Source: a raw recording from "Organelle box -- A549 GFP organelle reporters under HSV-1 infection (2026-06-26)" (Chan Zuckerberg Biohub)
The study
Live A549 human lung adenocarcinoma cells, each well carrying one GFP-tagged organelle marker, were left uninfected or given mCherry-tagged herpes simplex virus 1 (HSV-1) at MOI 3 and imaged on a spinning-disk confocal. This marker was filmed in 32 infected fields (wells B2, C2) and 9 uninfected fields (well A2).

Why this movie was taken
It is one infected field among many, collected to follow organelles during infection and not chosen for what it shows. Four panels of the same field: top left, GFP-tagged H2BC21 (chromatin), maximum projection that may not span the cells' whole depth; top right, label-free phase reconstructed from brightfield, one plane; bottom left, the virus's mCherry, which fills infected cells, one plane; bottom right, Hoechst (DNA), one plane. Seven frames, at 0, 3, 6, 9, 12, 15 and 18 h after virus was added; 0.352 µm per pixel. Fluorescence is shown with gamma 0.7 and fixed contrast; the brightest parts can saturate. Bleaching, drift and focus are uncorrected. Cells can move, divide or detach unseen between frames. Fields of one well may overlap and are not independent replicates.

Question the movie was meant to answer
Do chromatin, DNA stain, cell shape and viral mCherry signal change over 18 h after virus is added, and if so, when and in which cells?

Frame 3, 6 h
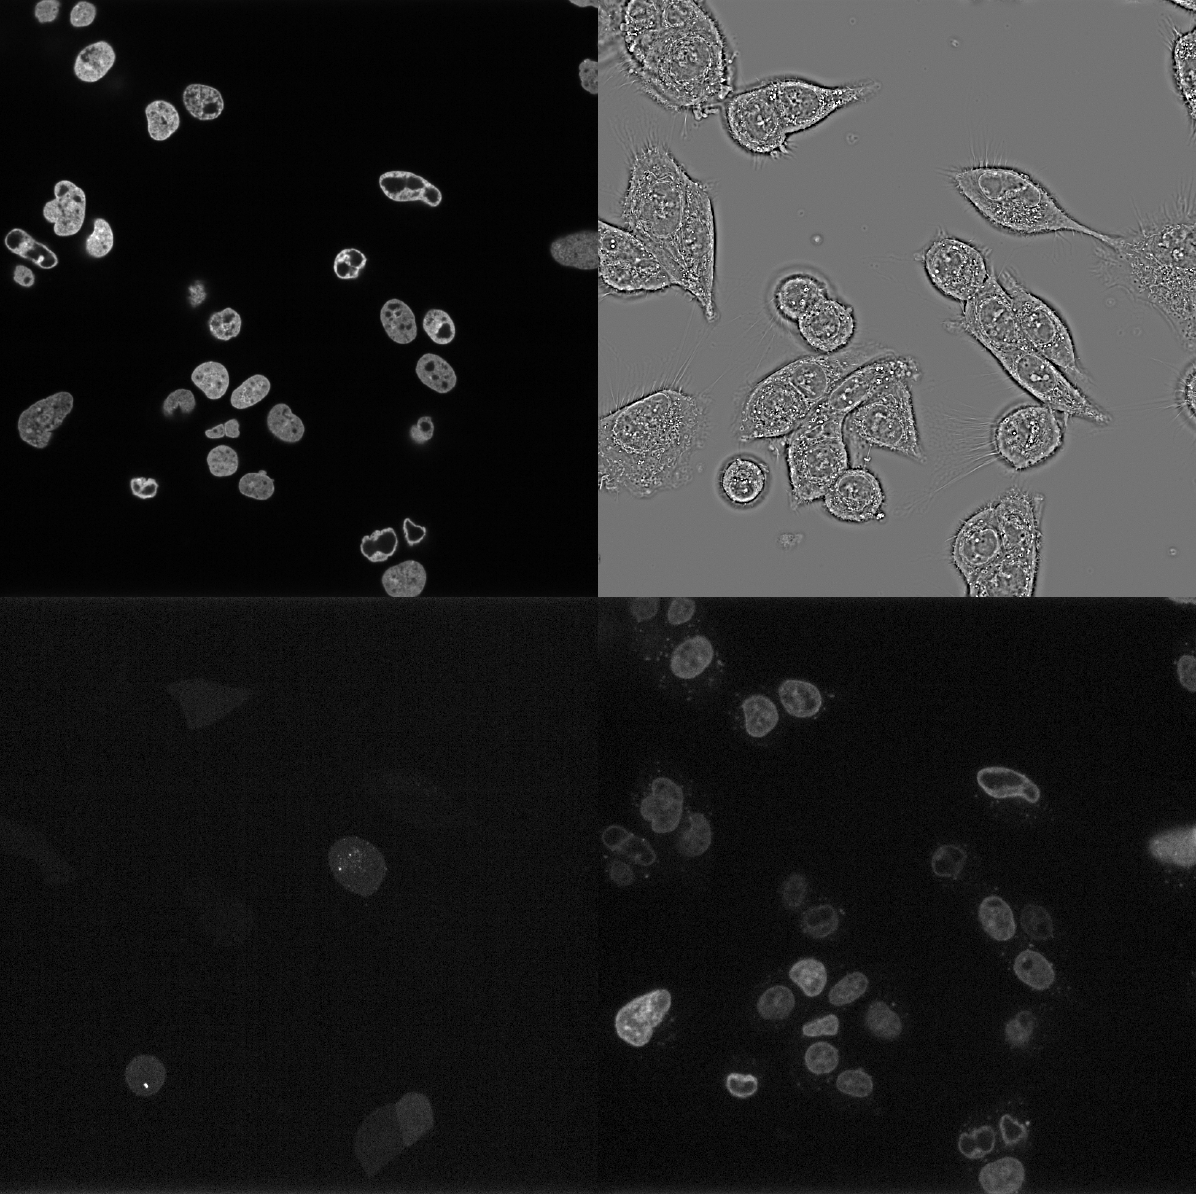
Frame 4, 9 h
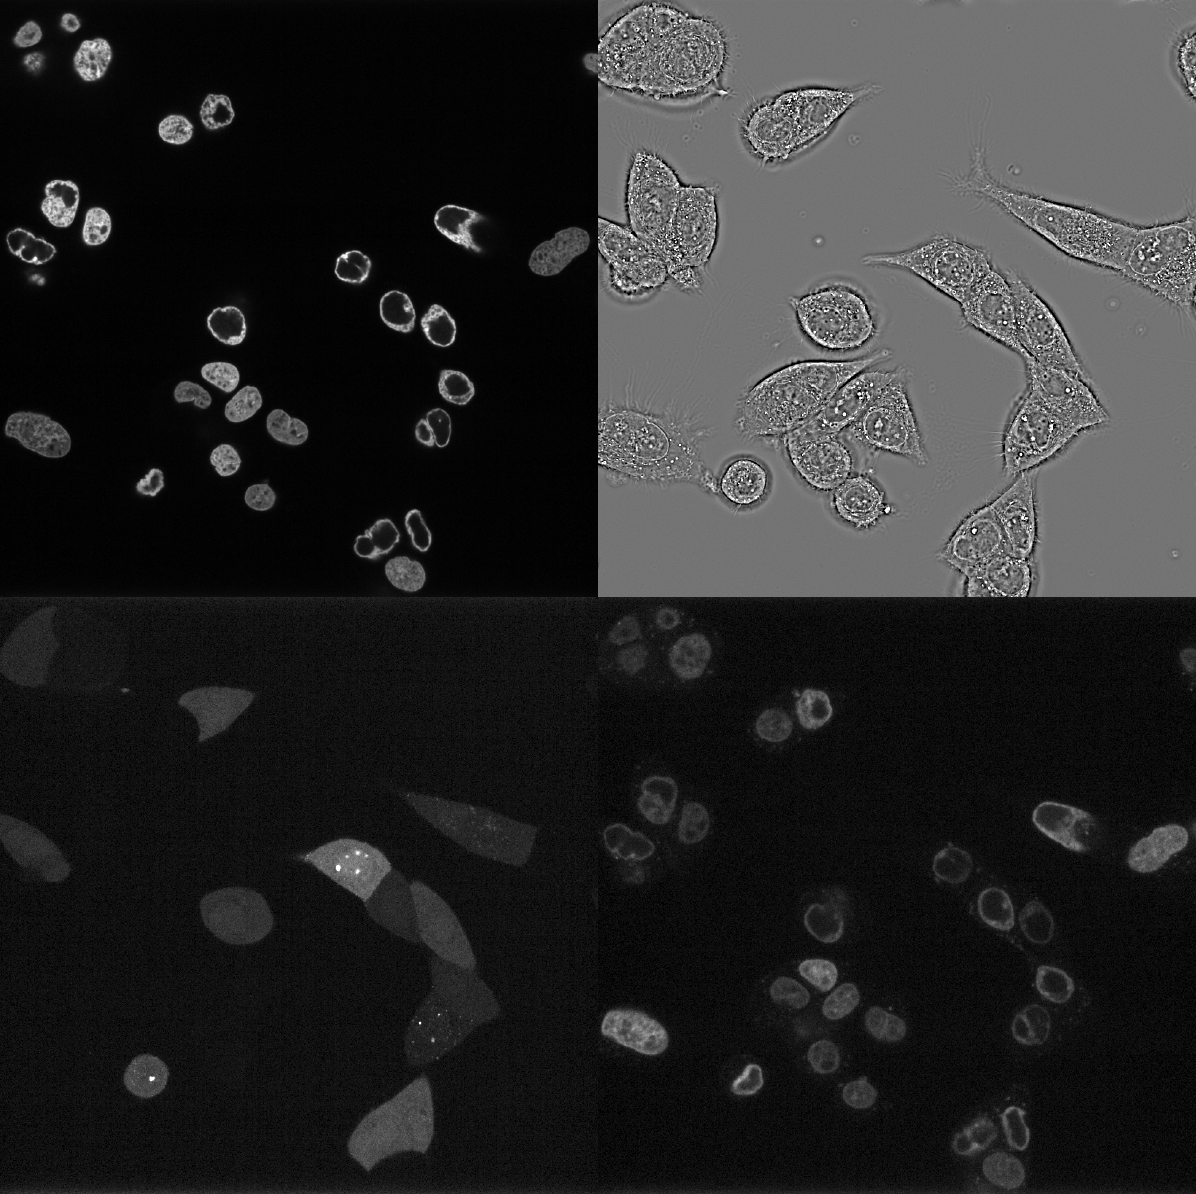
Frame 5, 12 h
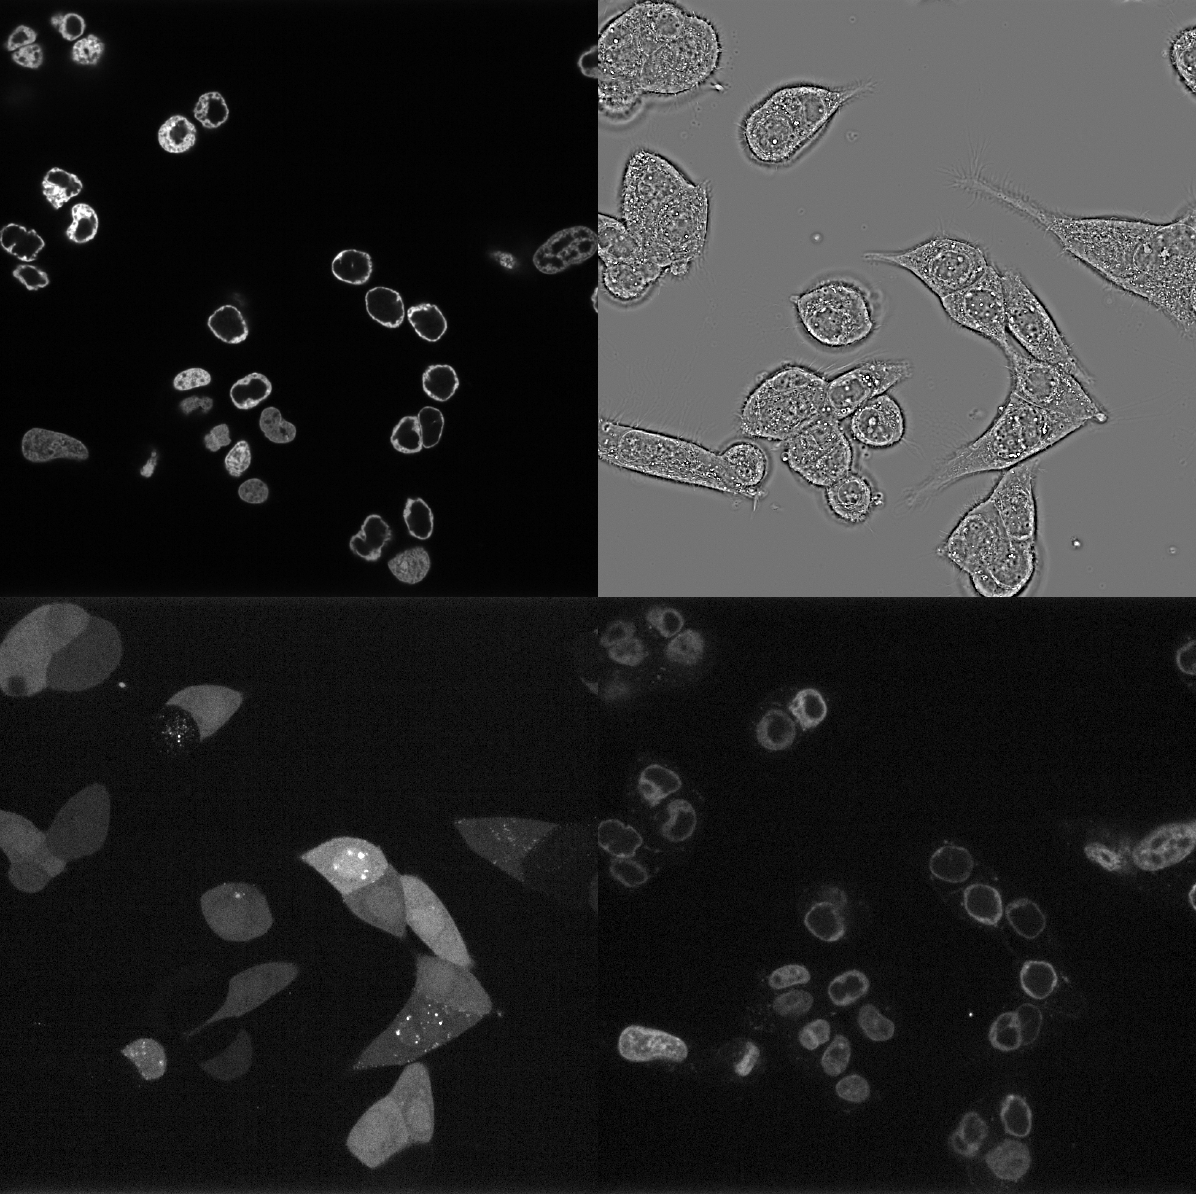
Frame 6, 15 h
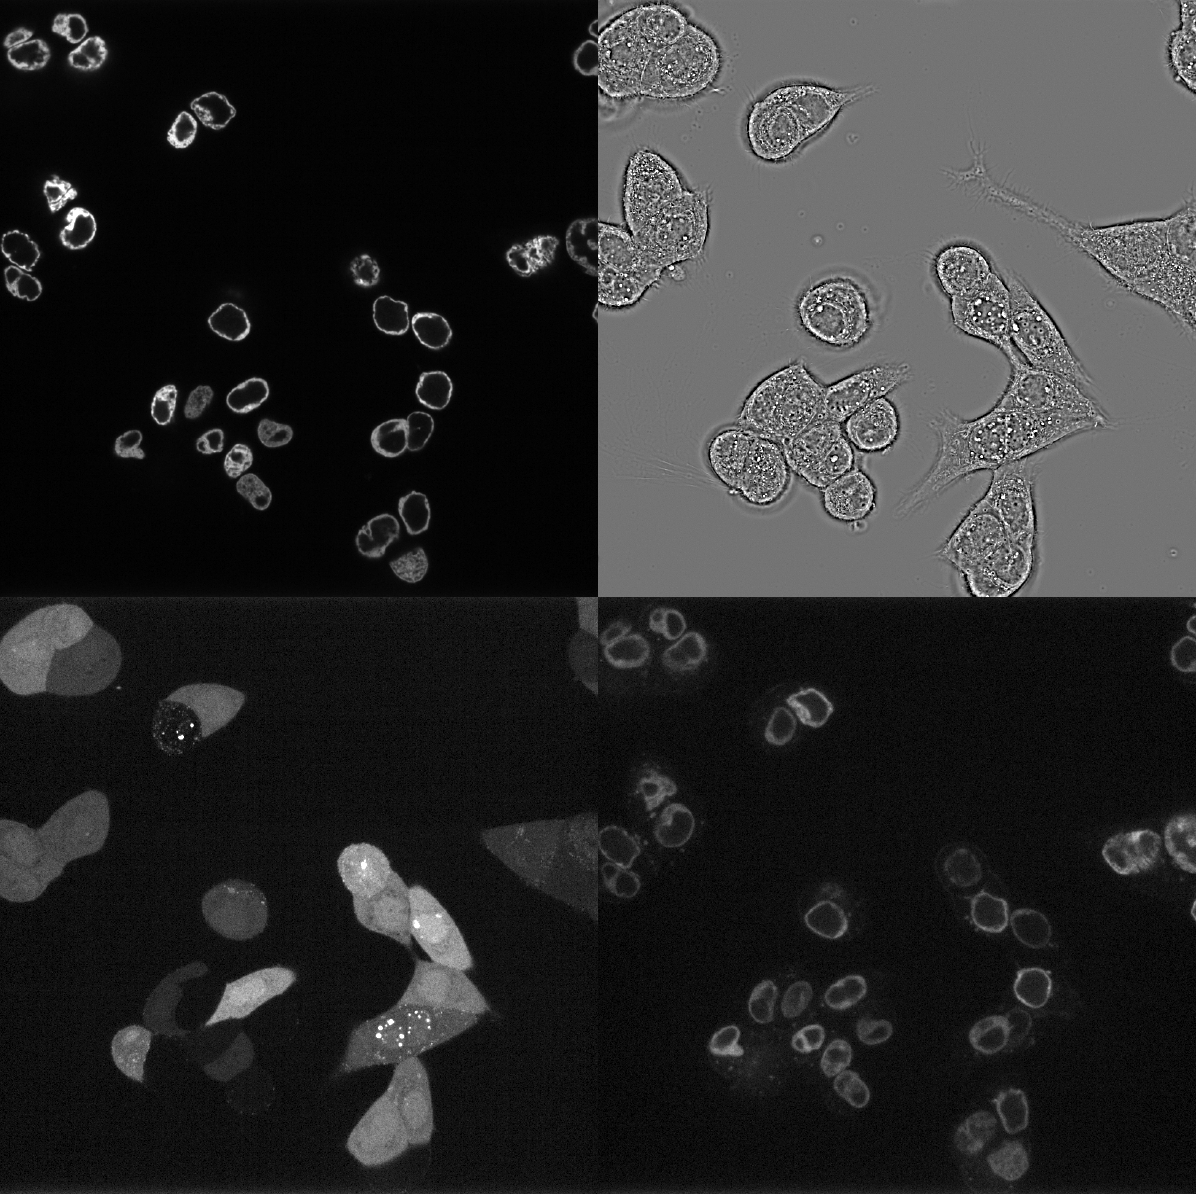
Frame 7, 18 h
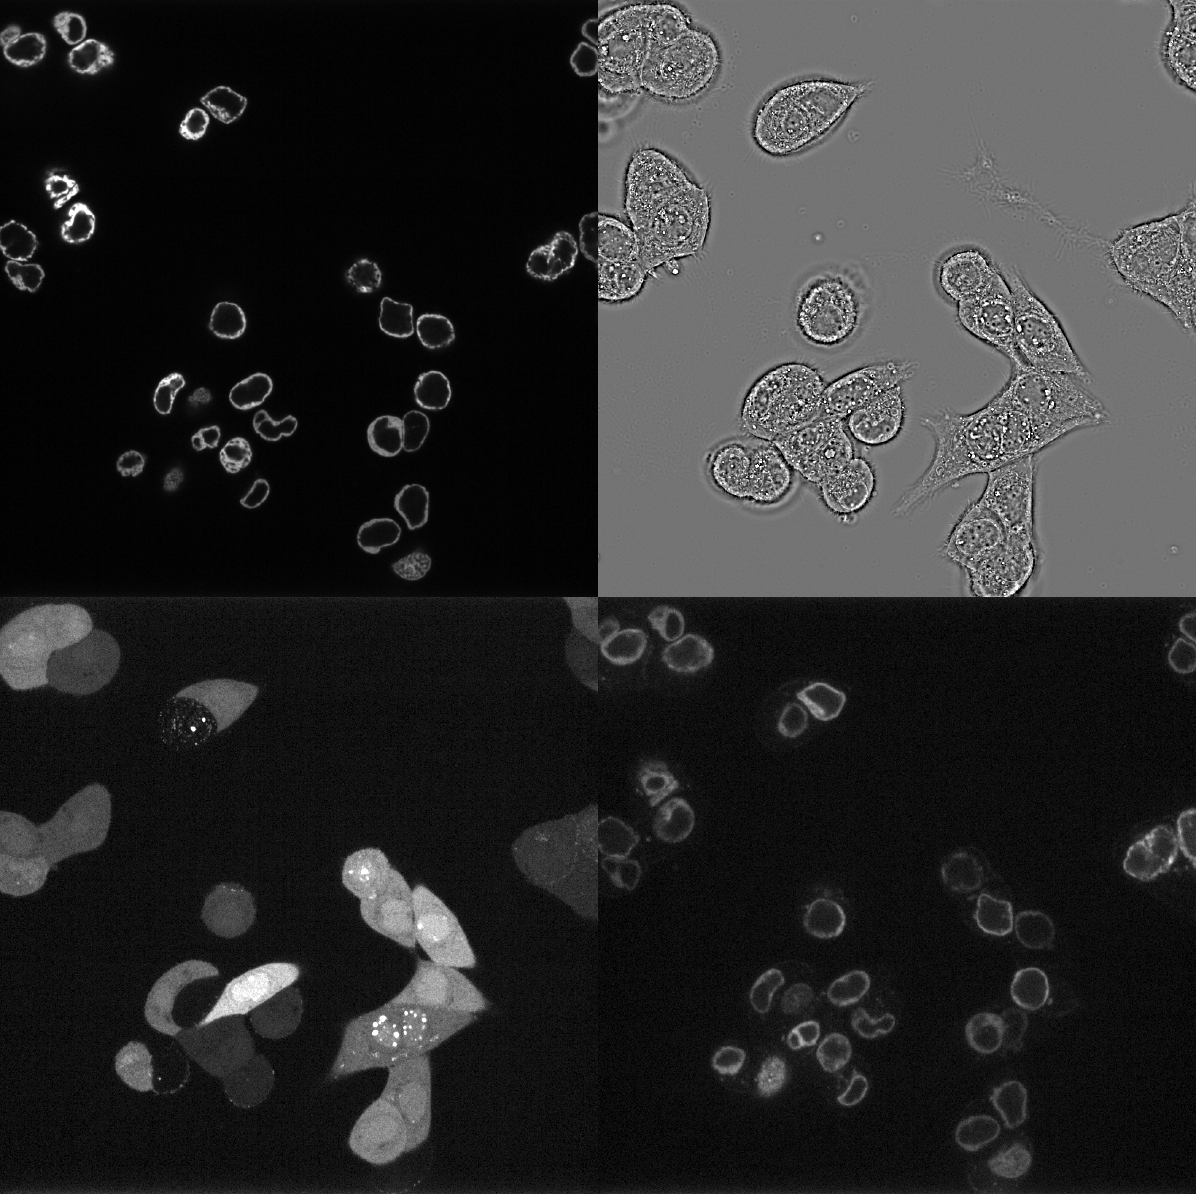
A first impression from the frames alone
MCherry foci form in selected cells, begin at very low reporter level and do not track diffuse brightness. Seen: the rounded cell at the top of the chain already has foci at 6 h, when its diffuse mCherry is barely above background. A lower chain cell goes from a few foci at 9 h to a dense cluster of large ones at 18 h, although its diffuse signal is no brighter than neighbouring cells that have few or none. The elongated island cell becomes the brightest in the field without an obvious comparable cluster. Inference: simple aggregation from overexpression is therefore unlikely to be the whole explanation. Established: mCherry resists acid and lysosomal proteases, so it can accumulate in lysosomes. The foci could report autophagy or lysosomal delivery, uptake of material from other cells, or assembly of a reporter-linked product, and may mark a cell-specific response to virus.

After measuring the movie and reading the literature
Viral red foci sit inside some infected nuclei
In about a quarter of herpes-infected cells the virus's red label also gathers into bright spots, and 319 of 332 strong spots lay inside the nucleus, which argues against lysosomes, although what the spots are made of was not tested.

What the foci are made of cannot be tested here: the record does not name the viral construct and there is no capsid, chaperone or lysosome stain. What can be tested is where they are, when, and in which cells.

After HSV-1 infection most cells fill evenly with mCherry, but some also carry bright spots. In the main movie the top chain cell has four foci at 6 h, and the lower chain cell goes from four at 9 h to seventeen over two nuclear outlines at 18 h, while three brighter neighbours have none or one. The pattern repeats in three of three other infected movies, reaching 29 of 116 mCherry-positive nuclei with at least two foci at 18 h, and is absent from 430 nucleus-frames of two uninfected movies.

Brightness predicts foci poorly. Correlation falls from 0.34 at 6 h to 0.12 at 18 h; among moderately bright cells the AUC is 0.55-0.58. Against this, foci-bearing cells do reach a somewhat higher maximum (326 v 229), foci never came before diffuse signal in 33 tracks, and the top chain cell was the brightest segmented nucleus at 6 h. Added test foci are mostly lost in the brightest cells, so the island cell's lack of foci proves little.

Location changes the interpretation. Of 332 strong foci, 319 lie in nuclear outlines, against 142 expected by area. The GFP outline is a projection, but the single-plane Hoechst outline agrees: 322 of 336, against 159. Autophagy, lysosomal delivery and uptake would put spots in the cytoplasm, so they are poor explanations of the large foci; they stay possible for weak peripheral puncta, which are mostly outside the nucleus.

Two expected features failed. Inside nuclei, foci do not prefer the most chromatin-poor places, and foci do not become fewer with time after 9 h. So assembly in the replication compartment is only one option.

The nearest opened work shows that fluorescent tags on capsid protein VP26 cause nuclear aggregates in a fraction of HSV-1-infected cells (PMC3432071). Misfolded reporter in virus-induced chaperone domains is the main rival (PMC2752995). The finding is real and repeatable, and probably a known kind of nuclear assembly or aggregation. What remains new is modest: live per-cell evidence that foci are not set by reporter level alone, and one clear cell with foci but almost no diffuse signal, too few to claim a separate class. Naming the construct and staining VP5, Hsc70 and LAMP1 would decide it.

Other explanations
1. Free mCherry or misfolded reporter held in VICE domains or other nuclear inclusions: about 20%. For: nuclear, early, beside replication compartments, take up a misfolded GFP (PMC2752995); foci show no preference for the most chromatin-poor spots. Against: does not explain peripheral puncta or the one cell with foci and almost no diffuse signal. Untested: Hsc70 stain.
2. Lysosomal or autophagic accumulation (first reader's lead option): about 5% for the large foci. Against: 319/332 nuclear. For small extranuclear puncta it remains open; lysosomes, vesicles and virions cannot be separated here.
3. Uptake from neighbours: about 2% for large foci. For: the dark foci-bearing cell touches a bright one. Against: nuclear position, and that cell's own chromatin is cleared at 12 h.
4. Concentration-driven aggregation of one reporter: about 7%. For: foci-bearing tracks reach a somewhat higher diffuse maximum (median 326 v 229, p = 0.02), foci never precede diffuse signal (0 of 33), and early correlation is positive (0.34). Against: foci at diffuse 21-68 but none in well-detected cells at 200-490.
5. Artefact, bleed-through or autofluorescence: about 1%. Uninfected wells are blank, and foci have no matching bright GFP or Hoechst spots.
Projection: the GFP outline is a maximum projection, so a focus above or below a nucleus could look nuclear; mCherry and Hoechst are single planes and give the same result. The single mCherry plane and saturation may hide foci, so the positive fraction may be underestimated. No averaging over time was used.

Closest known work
Nearest opened: PMC3432071 (passages read). VP26 capsid tags in HSV-1 form large nuclear aggregates, depending on tag, cell type and time; GFP-VP26 (virus also carrying gD-mRFP) gave aggregates in 25% of nuclei at 6 h and 70% at 10 h, mRFP-VP26 fewer and later. Same: nuclear spots in a subset of infected cells, plus small extranuclear dots. Different: Vero cells, fixed, known fusion. Left as new: live per-cell comparison of nuclear foci with diffuse reporter in A549 cells, with an unnamed construct.
PMC5977239 (passages read): HSV-2 VP26-mNeonGreen with nuclear, cytoplasmic and membrane fluorescence, occasionally whole-cell; cites aggregates and reversion of earlier tagged strains to non-fluorescent virus. Different virus and tag.
PMC2752995 (passages read): VICE nuclear foci take up misfolded protein. Different label.
PMC6570482 (passages read): HSV-1 cell-to-cell variability in timing and ICP4 localisation. Different reporter.
PMC3931630 and PMC7948757: search openings only; mCherry in lysosomes, and an HSV-1 dual reporter.

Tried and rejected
Foci before diffuse signal: in 33 foci-bearing tracks, same frame in 10, later in 23, earlier in 0; onset can be at a low fraction of the later maximum (lowest 0.03-0.17). Brightness not wholly irrelevant: median maximum 326 v 229, p = 0.02. Counting all detections gave weak nuclear enrichment (541 v 423 expected), because weak hits include cell edges and peripheral puncta; the split by strength was made after seeing this, then repeated with an independent Hoechst outline. Exclusion of foci from chromatin within the nuclear interior: not found (GFP rank 0.51, Hoechst 0.58). Fewer, larger foci with time: count flat after 9 h, strength rises only from 6 to 9 h. A separate diffuse-poor class: rests on one convincing cell. No marker tests lysosome or capsid identity.

